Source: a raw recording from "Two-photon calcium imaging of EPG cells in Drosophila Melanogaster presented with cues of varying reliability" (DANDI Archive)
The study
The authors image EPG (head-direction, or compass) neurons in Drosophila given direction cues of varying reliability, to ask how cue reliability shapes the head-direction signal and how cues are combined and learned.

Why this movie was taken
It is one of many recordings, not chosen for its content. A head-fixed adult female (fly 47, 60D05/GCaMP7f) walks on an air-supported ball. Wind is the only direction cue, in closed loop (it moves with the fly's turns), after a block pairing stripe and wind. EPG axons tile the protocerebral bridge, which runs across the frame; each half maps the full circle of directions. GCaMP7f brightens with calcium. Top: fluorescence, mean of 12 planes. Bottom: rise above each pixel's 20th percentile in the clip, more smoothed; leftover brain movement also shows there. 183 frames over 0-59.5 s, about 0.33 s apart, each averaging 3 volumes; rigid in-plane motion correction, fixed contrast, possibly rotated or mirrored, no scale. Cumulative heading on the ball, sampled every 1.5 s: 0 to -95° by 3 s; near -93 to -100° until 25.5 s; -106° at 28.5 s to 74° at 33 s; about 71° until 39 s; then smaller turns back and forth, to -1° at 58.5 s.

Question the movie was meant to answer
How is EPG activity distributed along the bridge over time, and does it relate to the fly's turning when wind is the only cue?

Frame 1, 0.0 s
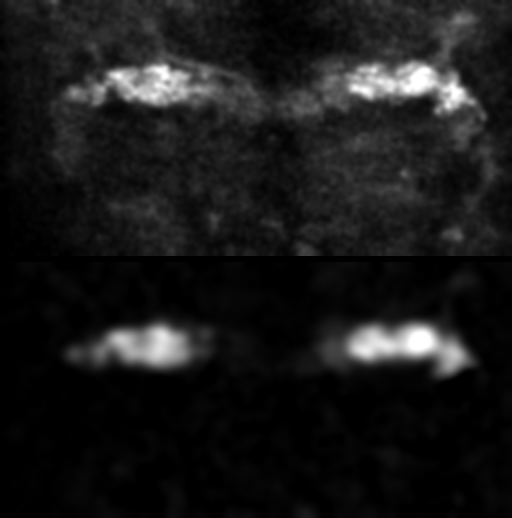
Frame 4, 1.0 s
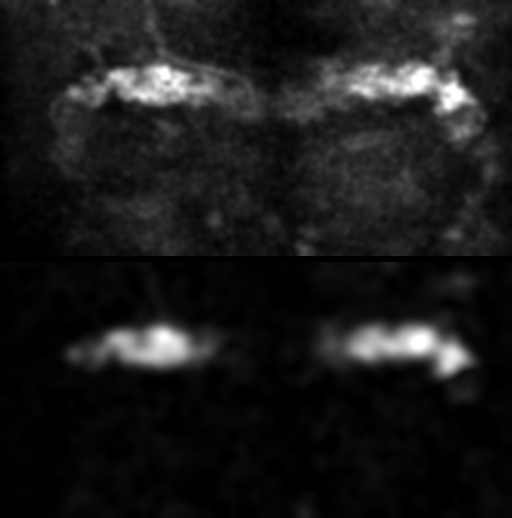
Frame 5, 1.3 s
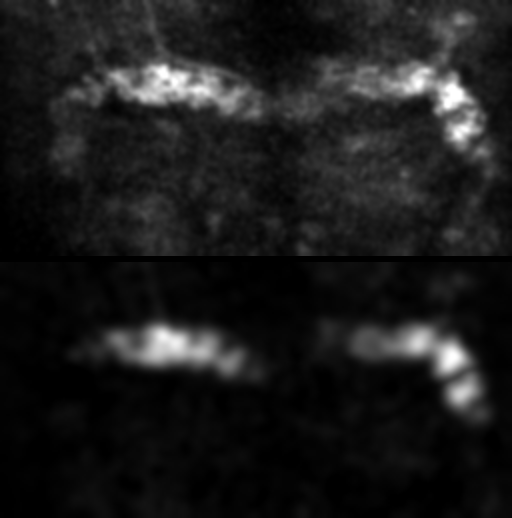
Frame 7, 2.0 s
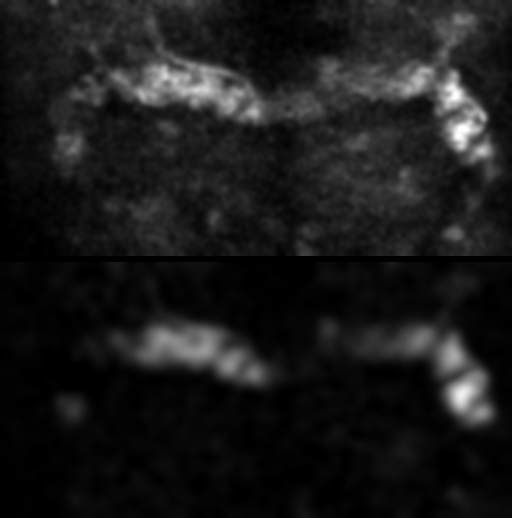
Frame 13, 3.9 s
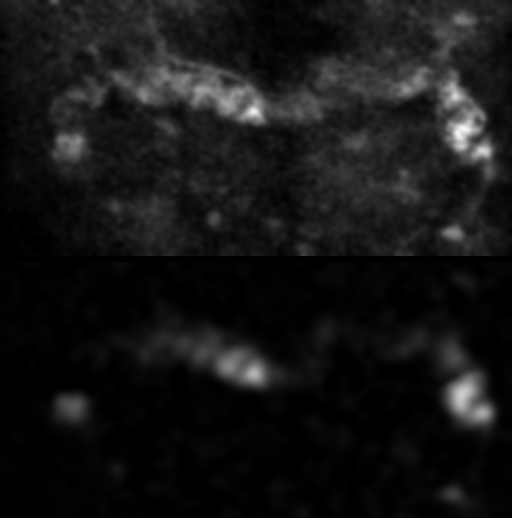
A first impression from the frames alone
The bump's relation to heading slips by about 70-80° early, persists through a 180° turn, then is cancelled while the bump stays put. Seen: the bump moves about 165-205° by 6.5 s against a sampled turn of about 95°. It then follows the 180° positive turn at nearly full size, so the mismatch survives. After 39 s heading falls by about 70° with almost no lasting bump movement, and bump and heading both end near their opening values. Known: the offset between bump and heading can drift or slip when cues are weak. Inference: self-motion may have been over-counted, with wind later restoring the original offset. The closing match could also be chance. The pattern bears directly on how reliably wind anchors the compass after pairing with the stripe.

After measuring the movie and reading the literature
One fly's compass looks unevenly stretched
In one minute of recording from one fly, the brain's compass signal stayed near one spot over about 80 degrees of facing directions and lay nearly opposite when the fly faced further round, so the apparent compass error and its later disappearance need no correction by wind, although the cause was not tested.

What could not be tested comes first. Heading is given every 1.5 s, wind position not at all, and only one minute of the session was available. I did not run a drift surrogate. The cause of what follows is therefore open.

EPG neurons carry the fly's sense of direction as a bump of activity repeated in each half of the protocerebral bridge. The first reader saw the bump overshoot a turn, follow the next faithfully, then stay still while the fly turned back, so that bump and heading ended as they began.

The events are real. The bump moved 137°, then 178°, for a sampled turn of 95°; part of this came at 6 s with no sampled turn. It moved back about 177° for a 180° turn. It then stayed within 15° of one place in 85% of frames while heading ranged from 74 to -8°. The halves agree (r 0.99), and motion and background are stable. The size of the overshoot is uncertain, about 50-115°, because it depends on normalisation and the bump is dimmer there.

Restoration by wind is not supported. The bump is already at its opening place at 33 s, when heading is 74° away; the offset closes because the fly turns beneath a stationary bump. One curve covers the settled states: 20 of 20 samples from -8 to 74° lie within 32° of one position, and 18 of 18 near -95° lie at 131-179°. It predicts left-out blocks to 18-20°, against 31-34° for a constant offset, at 0.4 s lag (25 against 32-35° at zero lag). But there was one stay near -95° and one return to 0°, and at zero lag one mid-turn sample lies off the plateau.

In the same fly with a bright stripe the curve again does better, though similar headings sometimes gave different positions. It did not do so clearly in the two other flies tested: 2 of 4 movies, 1 of 3 flies. Offset swings occur in 5 of 5 other movies, and offsets 40 s or more apart agree within 10° in 17% of pairs, so drift with chance closure remains a serious rival.

A stretched cue map and a bump that sticks would both fit. The nearest paper names such signs for a discrete compass and found no apparent sign of them in darkness. The source paper makes offset variability its measure and reports individual differences; I found no plateau described in the passages read. What is left is one fly's uneven compass mapping, worth checking at full rate.

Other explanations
(a) First reader: self-motion over-counted, then wind restores the offset. For: offsets -3, about 81, then about 1°. Against: no corrective bump movement; the bump is already at its opening position at 33 s and heading moves beneath it. Not excluded, because a restoring push could cancel each turn. Likelihood 0.12. 
(b) Ordinary drifting offset with chance closure. For: swings in 5 of 5 other movies; two offsets at least 40 s apart agree within 10° in 17% of pairs (12-21% per movie; pairs not independent), and 9-21% include an excursion of at least 70° first; fixed-heading drift is seen here. Against: the uneven curve predicts left-out blocks better in both clips of this fly. Likelihood 0.25. 
(c) Sticky bump, failing to integrate slow turns: one mechanism inside the best account. For: excursions that return in 1-2 s. Against: heading also rebounds near some (27 to 52°), and in the stripe clip the bump drifts smoothly at nearly fixed heading (0 to 56° over 7.5 s), so sticking is not general. 
(d) Missed turns or ball error: over-response (about 1.7) early and under-response (about 0.1) late oppose one scale error; brief unsampled turns between 1.5 s samples remain possible. Likelihood 0.08, including artefact. 
(e) Imaging: see tried_and_rejected.

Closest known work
Nearest: PMC11537979 (opened). Same: names drift to stereotyped orientations, failure to integrate small turns and bump speed depending on position as signs of a discrete compass. Differs: flies in darkness, no apparent sign of them in several flies. Left as new: only a single-fly resemblance to those signs with a cue present. PMC12321575 (opened): same data and preparation; offset spread and individual differences; no uneven map in the passages read. PMC9286743 (opened): model; says impaired integration at small velocities has been reported in flies. PMC5440168 (opened): bump tracks turns in darkness with drift and larger low-frequency shifts. PMC5328262 (opened): 270° arena mapped onto the full ring, so map spacing can change. PMC9729112 (opened): slow representational drift in EPG cells of controls. PMC4704792 and PMC7507644 are not in the collection.

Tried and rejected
Constant gain other than 1: best vector strength 0.88 at gain 1.10, the same as gain 1. Linear fit in cross-validation: 32-36°, no better than gain 1. Two fixed resting positions shared by both fly-47 clips: rejected; phase 150-210° is common to both, but the stripe clip otherwise spreads widely over 0-150°. Uneven curve in other flies: other3 24-30 against 27-32° (a linear fit does as well); other5 27-32 against 31-35° with short blocks but 44-79 against 31-41° with longer ones. The monotone fit fails in other6 (residual 153-160°) and other4 turns several circles. Imaging or processing: the mean of 12 planes and uneven brightness affect phase, since amplitude is 0.54-0.80 of opening in the -95° state and the slip varies by normalisation, so overshoot size is uncertain. They are unlikely to make the plateau, because the same measure detects a +60° excursion within it. Averaging 3 volumes blurs moves under 0.33 s. The 60 s excerpt, chosen for most turning of three random stretches, and the 1.5 s heading could mislead about lag, unsampled turns and how often this happens. A drift-surrogate test was not run (call limit).

